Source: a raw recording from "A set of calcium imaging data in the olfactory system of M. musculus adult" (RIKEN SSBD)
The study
Two-photon GCaMP imaging in living adult mice of sensory neuron cell bodies, their axon terminals in olfactory bulb glomeruli, and mitral/tufted (M/T) cells. The collection compares activity during nasal airflow (natural breathing, artificial sniffing or continuous flow) and during odors at several dilutions.

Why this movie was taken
It is one odor trial of many, not chosen for what it shows. A tracheotomized mouse receives butyric acid 1:100 (inferred from the file label) for 12 s, with artificial sniffing at one cycle per 0.6 s (inferred). GCaMP3 reports calcium in M/T cells, probably dendrites in glomeruli (inferred). Both panels show the same 433 x 24 µm strip, 0.66 µm per pixel. Top: fluorescence in gray, fixed contrast. Bottom: dF/F against the mean of 48-53 s, blurred by 4 µm; black no change, red +30%, yellow +80%, white +150% or more, blue -25%, cyan -50%. There are 276 frames, 0.101 s apart, each the mean of 3 scans, covering 48.0-75.9 s of an 81 s recording. Odor onset was not recorded; about 55 s is inferred from other trials of the series, so offset would be near 67 s. Motion and bleaching are uncorrected; detector offset is not subtracted.

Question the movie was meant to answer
Does M/T cell calcium change around the odor exposure and, if so, where along the strip, when, in which direction, and with any relation to the sniff cycle?

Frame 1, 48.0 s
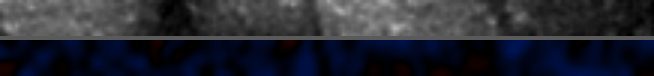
Mitral and tufted cells, the olfactory bulb's output neurons, are at rest here, before the inferred odor onset near 55 s. Their GCaMP3 forms patches of fine-grained neuropil roughly 80-115 µm wide, separated by dark gaps, a size and layout that fit neighbouring glomeruli filled with apical dendritic tufts. The brightest patch adjoins a dimmer one across a narrow seam, but resting brightness also depends on expression and depth, so it does not rank activity.

From other work, each glomerulus collects axons of sensory neurons expressing one receptor type. These axons release glutamate onto M/T tufts, directly and through external tufted cells, while periglomerular and granule cells inhibit the M/T cells. Calcium enters with spikes and synaptic drive, so an odor can raise it in some glomeruli and lower it in others where tonic firing is suppressed. Airflow alone can also drive sensory neurons, partly mechanically, so each artificial sniff may pace the bulb even without odor. Butyric acid will test which patches respond, and in which direction.

For now calcium lies close to its baseline mean, slightly below it over much of the strip, with a few faint positive specks. No patch stands out as a unit. The small deficit could be a low point in a sniff cycle or simply noise; one frame cannot tell.

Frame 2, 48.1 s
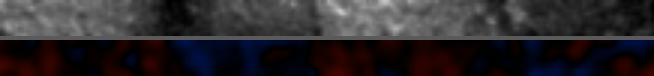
The mitral and tufted cells are still at resting baseline, and nothing here yet qualifies as a response. In a tenth of a second, GCaMP3 signal in the brightest patch and in the leftmost patch went from slightly below the baseline mean to slightly above it. The dark gap, parts of the dimmer patch beside it and parts of the far-right patch stayed slightly below. All of these departures remain faint and broken into specks.

A small rise shared by two patches could be the start of a calcium upswing driven by one artificial sniff, with airflow exciting sensory neurons that in turn depolarise the tufts. Shot noise or slight tissue movement would look the same, and the fine texture and patch edges did change a little. A sniff-driven rise should persist for several frames, because GCaMP3 decays over hundreds of milliseconds, and return about every 0.6 s, so the next frames can separate these readings.

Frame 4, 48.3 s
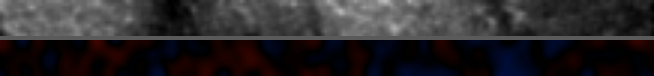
The mitral and tufted cells are still at rest, and the small upswing has already crested in the brightest patch and is falling. Averaged over that patch, GCaMP3 signal reached about +4% at 48.2 s and was back at baseline by 48.3 s, while the dimmer patch came up later, from about -2% to +2%. The leftmost patch stayed slightly positive in places.

A rise and fall this quick is compatible with one sniff weakly modulating ongoing activity. GCaMP3 decays over hundreds of milliseconds, which shrinks such a ripple but does not rule it out: the resting signal probably rests partly on tonic firing, so it can start to sink as soon as drive slackens. The delay between patches fits glomeruli with different latencies better than one tissue shift shared by all, though a small pulse or breathing movement is not excluded. Only 0.2 s, a third of a cycle, has passed, so a return after about 0.6 s is still needed to show a rhythm.

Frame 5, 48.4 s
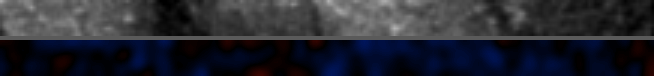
The mitral and tufted cells remain at rest, and their GCaMP3 signal is now sinking in a shallow dip that differs between patches. The brightest patch and the far-right tissue have fallen to about 3-4% below the baseline mean and the leftmost patch has lost its faint positive areas, whereas the dimmer patch still sits at baseline with a few positive specks.

A dip this shallow, touching several patches that should receive input from different receptor types, does not look like glomerulus-specific inhibition. The low phase of an airflow-paced rhythm is the likelier reading, with drive waning as the sniff ends and the dimmer patch running later than its neighbours. Tissue movement could add to it, because this mouse breathes through its trachea and chest movement can shift the brain independently of nasal airflow; but one shift in focus should not by itself spare the dimmer patch. The cycle has not yet closed, so locking cannot be claimed.

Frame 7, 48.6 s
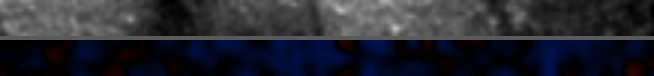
The mitral and tufted cells are still at rest, and the shallow dip bottoms out and begins to lift, patch by patch. GCaMP3 signal was lowest at 48.5 s in the brightest patch and the far-right tissue, each about 6% below the baseline mean, and both were partway back by 48.6 s. The leftmost patch dipped less, to about -3%, and regained a few faint positives. The dimmer patch was late once more: it kept falling and reached its own low, about -4%, at 48.6 s.

About one cycle has now been seen: the brightest patch crested at 48.2 s and bottomed 0.3 s later, half of the expected 0.6 s sniff period. That fits airflow weakly driving the sensory axons on each sniff, with the dimmer patch's tufts following roughly 0.1 s behind. One cycle cannot prove locking, and a brief positive at the leftmost patch's border with the dark gap shows that small tissue shifts can mimic signal where resting fluorescence is weak.

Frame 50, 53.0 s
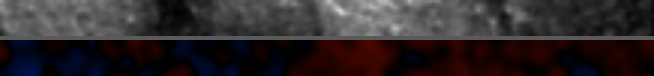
The mitral and tufted cells are still in the pre-odor state, and over these seven or so sniffs their GCaMP3 ripple has proved to be a regular rhythm at the sniff period, about 0.60 s. No glomerulus has taken up a sustained new calcium level. The ripple is about ±4% in the brightest patch, ±3% in the far-right patch and ±2-2.5% in the leftmost and dimmer ones. In the latest cycle the brightest patch was high at 52.4-52.5 s, low at 52.7-52.8 s and high again at 53.0-53.1 s.

The patches keep different phases: the dimmer patch crests about 0.1 s after the brightest one. In other work sensory axons and M/T cells also lock to the sniff without odor, partly through mechanosensation (PMC7378796), so weak airflow drive with glomerulus-specific latency is probably the main cause. Breathing-linked movement may add a little, but movement shared by all patches would not keep one of them late. An odor response must outlast or exceed this ripple.

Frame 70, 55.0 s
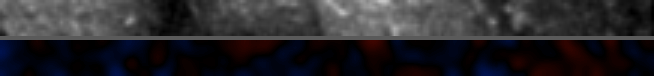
The mitral and tufted cells have reached the inferred odor onset without an odor response; they are still running only the weak, sniff-paced ripple. GCaMP3 signal was low in the brightest patch and the far-right tissue at 54.5 s. It rose there first at 54.7 s, was raised over most of the strip by 54.8-54.9 s, and was back near baseline, in mixed specks, at 55.0 s. This crest comes about 1.8 s after the one at 53.0 s, or three sniff periods, so the rhythm has held its pace throughout.

The dimmer patch again lagged, turning broadly positive only at 54.9 s. Different latencies of airflow-driven sensory input could produce this order. The crest stays within about +3 to +7% in every patch. The dark gap rose slightly too, so out-of-focus light or a little breathing-linked movement probably contributes there. If odor has arrived, it has not yet recruited any glomerulus above this ripple.

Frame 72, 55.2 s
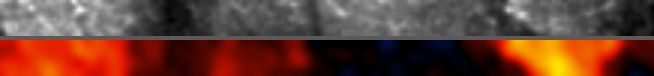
The odor has now probably reached the bulb: mitral and tufted tufts in two patches begin a large calcium rise, and they start at different times. The far-right patch leads, passing about +30% at 55.1 s and nearing +80% in places at 55.2 s. The leftmost patch shows only faint positives at 55.1 s, then jumps to roughly +30-50%. The dimmer patch rises more weakly, while the brightest stays near baseline. Both strong responses fill areas about 80-90 µm wide with fairly sharp edges, as expected if each glomerulus is driven by its own receptor type.

The far-right lead of about 0.1 s probably reflects sensory neurons more sensitive to butyric acid, which reach threshold sooner. Shared tissue movement cannot easily explain brightening that spares the brightest patch. The weak rise in the dark gap may be out-of-focus light from responding tufts. Whether sniffs pace this response needs several more cycles.

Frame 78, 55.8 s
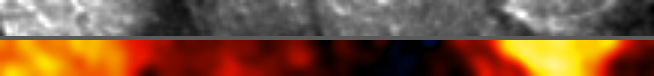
The odor-driven mitral and tufted tufts now show different temporal patterns: the leftmost patch appears to follow the sniff cycle, while the far-right patch holds its calcium up. GCaMP3 signal in the leftmost patch peaked near +60-80% at 55.3-55.4 s, fell to about +30% by 55.7 s, then jumped again at 55.8 s. Its steep rises lie about 0.6 s apart, one sniff period. This fall over about 0.3 s is plausible for GCaMP3, and the swing far exceeds the pre-odor ripple, so it is probably mostly neural.

The far-right patch climbed to roughly +80-100% and sagged only slightly before strengthening again. Stronger receptor input, probably reinforced by slow excitation within the glomerulus, could keep its tufts active between sniffs.

The dimmer patch lagged, peaking near +30% at 55.4-55.5 s, with no clear rebound yet. The patch brightest at rest stayed within its ripple, showing neither recruitment nor convincing inhibition. Two upstrokes support sniff locking without proving it.

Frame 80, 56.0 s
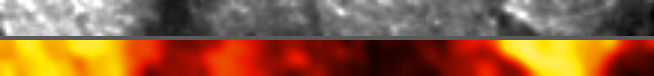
The second sniff-paced calcium rise now reaches a third set of mitral and tufted tufts: the dimmer patch rebounds, which the last note had not yet seen. Its GCaMP3 signal climbs from about +16% at 55.8 s to +27% at 56.0 s on average, and to about +40% in the part nearer the dark gap. The leftmost patch crests near +80% at 55.9 s and has already begun to ease. Its crests are about 0.5-0.6 s apart, and the dimmer patch trails it by up to 0.1 s, which favours sniff-locked drive with a glomerulus-specific delay. The dimmer patch probably receives weaker input that takes longer to recruit its tufts. The dark gap between them stays lower, so light spilling from the leftmost patch is a poor explanation.

The far-right patch holds near +90-100%, fading slightly at one edge. The patch brightest at rest moves from about +2% to +10%, a little above its pre-odor crests. That is too small to call recruitment, and part of it may be light from responding neighbours at its flanks.

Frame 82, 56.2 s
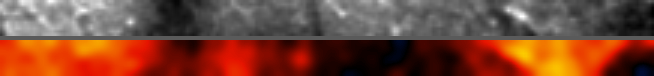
The mitral and tufted tufts are now between sniff-driven volleys, and calcium falls in all three responding patches. The leftmost patch drops from about +73% to +44% in 0.2 s, repeating the decline after its first crest. The dimmer patch eases later and less, from about +27% to +20%, in keeping with its delay. The far-right patch, which sagged only slightly after the first sniff, now falls from near +87% to +56%, so its tufts follow the sniff too, from a higher floor.

Sensory input probably wanes between sniffs, while calcium clearance and GCaMP3's slow decay leave a residue for the next volley to build on. The patch brightest at rest slips back from about +10% to +3%, with specks just below baseline. That shared dip is too small and patchy to call inhibition, but movement may exaggerate the falls elsewhere slightly.

A small spot near the seam in the dimmer patch stays near +30% as its surroundings fade, possibly a separate dendritic process.

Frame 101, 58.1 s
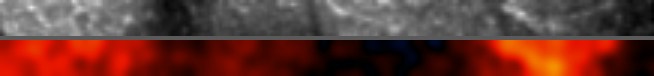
The odor-driven mitral and tufted tufts have settled into a repeating calcium volley on each artificial sniff, with a fixed order across glomeruli. The far-right patch crests first, near +65% at 57.6 s. The leftmost follows, near +68% at 57.7 s, and the dimmer patch crests last, near +24% at 57.8 s. By 58.1 s the far-right patch is climbing again while the other two remain low, about 0.6 s after its previous upswing, which firmly supports sniff locking.

Odor has also changed timing. The patch brightest at rest still ripples weakly at its old phase and serves as a clock: the far-right tufts, which crested slightly after it before odor, now crest about 0.1 s before it, and the leftmost tufts have also moved ahead of it. Stronger receptor input probably brings tufts to threshold earlier in each sniff; such phase advance is known from mitral cells (PMC7378796).

The far-right patch dropped to about +29% at 58.0 s, close to the leftmost patch's trough, so its higher floor has not lasted. Its crest is also about a third below the first ones, probably through receptor adaptation or growing inhibition. The spot near the seam brightened again, strengthening the case for a dendritic process.

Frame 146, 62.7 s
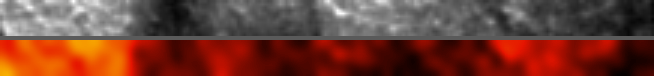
The mitral and tufted tufts are still firing calcium volleys paced by the sniff, but their balance has shifted during sustained odor: the far-right glomerulus is fading while the leftmost keeps its strength. The far-right patch now crests near +40% at 62.4-62.5 s, down from about +65% at 57.6 s, and falls to roughly +13% at 62.3 s, losing much of its former floor. The leftmost still swings from about +23% to +64%. The dimmer patch is weaker, cresting near +16-18%.

The crest order persists: far-right, then leftmost, then dimmer patch, so sniff timing survives the drop in amplitude. Weaker odor delivery or bleaching should also have reduced the leftmost patch, so glomerulus-specific adaptation is more likely. In other work, glomerular habituation over tens of seconds was traced to the sensory neurons (PMC4585128); local inhibition of glutamate release or of the tufts could add to it.

The patch brightest at rest shows no inhibition. It now swings from near baseline to about +12-14%, well above its pre-odor crests of about +4%, so weak excitation is creeping in there, unless light from neighbouring glomeruli or slow tissue drift produces it.

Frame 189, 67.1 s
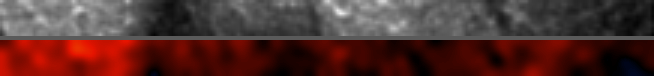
The mitral and tufted tufts still follow the sniff just before the inferred odor offset, but the glomeruli have adapted to different degrees. The far-right patch crests near +34% at 66.7 s, only a little below its +40% at 62.4 s, so its decline has slowed. It then empties to about +10% by 67.1 s. The leftmost patch crests about 0.1 s later, near +57%, and returns to about +23%, a slightly smaller swing than before.

The dimmer patch has lost its raised floor rather than its volley. It now swings between about +5% and +15-17%, nearly as far on each sniff as early in the odor but from a lower base, and its crest has slid back to about 0.05 s after the brightest patch's. Its weak drive probably still arrives with each sniff, while adaptation removes the sustained part. The brightest patch crests at a similar level, about +16%, so the two can no longer be told apart by size alone.

The last crests show no sign that odor has left. The low calcium at 67.1 s is the expected between-sniff trough, so offset will show only if the next volley shrinks or fails.

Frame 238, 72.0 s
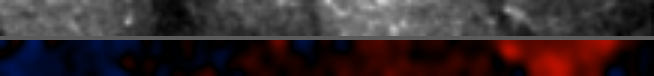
The odor has probably been shut off, and both strongly driven glomeruli fell silent before parting ways. No volley followed the one cresting at 66.7-66.8 s. Calcium in the leftmost and far-right tufts drained to baseline by about 67.5 s and then lay some 4-6% below it, although the brightest and dimmer patches kept their airflow ripple, so sniffing had not stopped.

The far-right tufts then came back. After roughly 2 s with almost no response they crested near +6% at 69.2 s, +16% at 69.8 s, +21% at 70.4 s and +27% from 71.0 s on, emptying to about +6% between sniffs. This is about three times their pre-odor swing. Simple lingering of butyric acid fits poorly, because volleys from a clearing odor should shrink without a gap. More likely inhibition or adaptation first silenced the glomerulus, and its airflow response then returned with extra gain; a trace of residual odor on receptors regaining sensitivity remains possible.

The leftmost tufts stay about 5% below baseline with no sniff ripple, which probably reflects lingering inhibition or adapted sensory input lowering tonic firing. Uniform bleaching fits poorly, because the brightest patch still swings from near baseline to about +13%.

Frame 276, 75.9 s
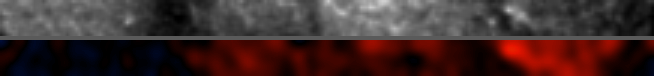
The far-right mitral and tufted tufts keep firing sniff-paced calcium volleys about 9 s after the inferred odor offset, while the leftmost tufts begin to recover. The far-right patch falls to about +8% at 75.5-75.6 s, climbs steeply to a crest near +27% at 75.8 s and is already easing at 75.9 s. Its crests have stayed at about +25-29% since 72.0 s, with no sign of decay. A lasting gain in this glomerulus's airflow response explains such a plateau more easily than odor clearing from the nose, though a steady trace of odor in mucus or tubing could do the same. In other work, small transients straight after odor have been put down to incomplete clearance (PMC6597857).

The leftmost patch dips to about -4% at 75.5-75.6 s but reaches baseline at 75.3 and nearly so at 75.9 s, one sniff apart. Its ripple, absent at 72.0 s, is back to about its pre-odor size, so inhibition or sensory adaptation is probably wearing off, with the mean still slightly low. The dimmer patch ripples between baseline and about +8%, and the brightest between about +1% and +10%. Tissue movement may contribute to these small swings.

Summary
Each glomerulus gathers axons of sensory neurons sharing one receptor type. Their glutamate drives mitral/tufted tufts, while local interneurons restrain them. From 48.0 to 55.0 s the tufts showed only a weak GCaMP3 ripple of about ±2-4% at the 0.60 s sniff period, with the dimmer patch about 0.1 s late. At 55.1-55.2 s the far-right tufts began a large calcium rise. The leftmost followed within about 0.1 s, and the dimmer patch rose more weakly. All three then fired a volley on each sniff, cresting in a stable order.

During sustained odor the far-right crests fell from about +85-90% to +34%. The dimmer patch lost its raised floor and crested near +15%, while the leftmost declined modestly, from about +75-80% to +57%. This uneven loss probably reflects receptor adaptation and local inhibition. After about 67 s both strong responses stopped and fell slightly below baseline. The far-right tufts stayed nearly silent for about 2 s, then regrew sniff-locked volleys from 69.2 s to a plateau near +27%, well above their pre-odor ripple. The leftmost tufts stayed about 5% low and were recovering by 75.9 s.

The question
The movie answers most of this clearly for one trial. Calcium rises at 55.1-55.2 s in the leftmost, dimmer and far-right patches. The patch brightest at rest is never strongly recruited, but its crests creep from +4% to about +16%. The leftmost response lasts about 12 s, matching the inferred odor period, although onset was not recorded. Sniff locking is firm before, during and after odor. No sniff signal was recorded, so absolute phase is unknown, but relative to the brightest patch's ripple the far-right volley moves about 0.15 s earlier with odor and only partly returns. Decreases appear only after odor: about 5% in the leftmost and, briefly, far-right patches. They are small, but three further trials of this odor show the same, so random focus drift is a poor explanation. Without an air-only trial, effects of odor and of valve switching cannot be separated.

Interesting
1. The far-right glomerulus falls silent for about 2 s after odor although sniffing continues, then responds to each sniff about three times more strongly than before odor. This recurs in the three other trials and is quite certain; its cause is not. Inhibition or adaptation wearing off onto an enhanced airflow response, or residual odor on recovering receptors, could explain it. Test: record sensory terminals there, purge with clean air, or pause sniffing after odor.

2. The leftmost tufts drop about 5% below baseline after odor, lose their airflow ripple and recover over several seconds. This could be lingering inhibition or reduced tonic sensory drive. Confidence that it is neural is moderate to good. Test: a calcium-insensitive reference dye, then local GABA receptor block.

3. Odor shifts timing as well as strength. At rest the brightest patch crests before the far-right; in odor the order becomes far-right, leftmost, brightest, dimmer, and it holds while amplitudes fall. Phase advance may therefore carry odor information separately from amplitude. The order is secure, but lags are below or near one frame and depend on averaging many sniffs. Test: faster line scans with recorded airflow, across dilutions and sniff rates.

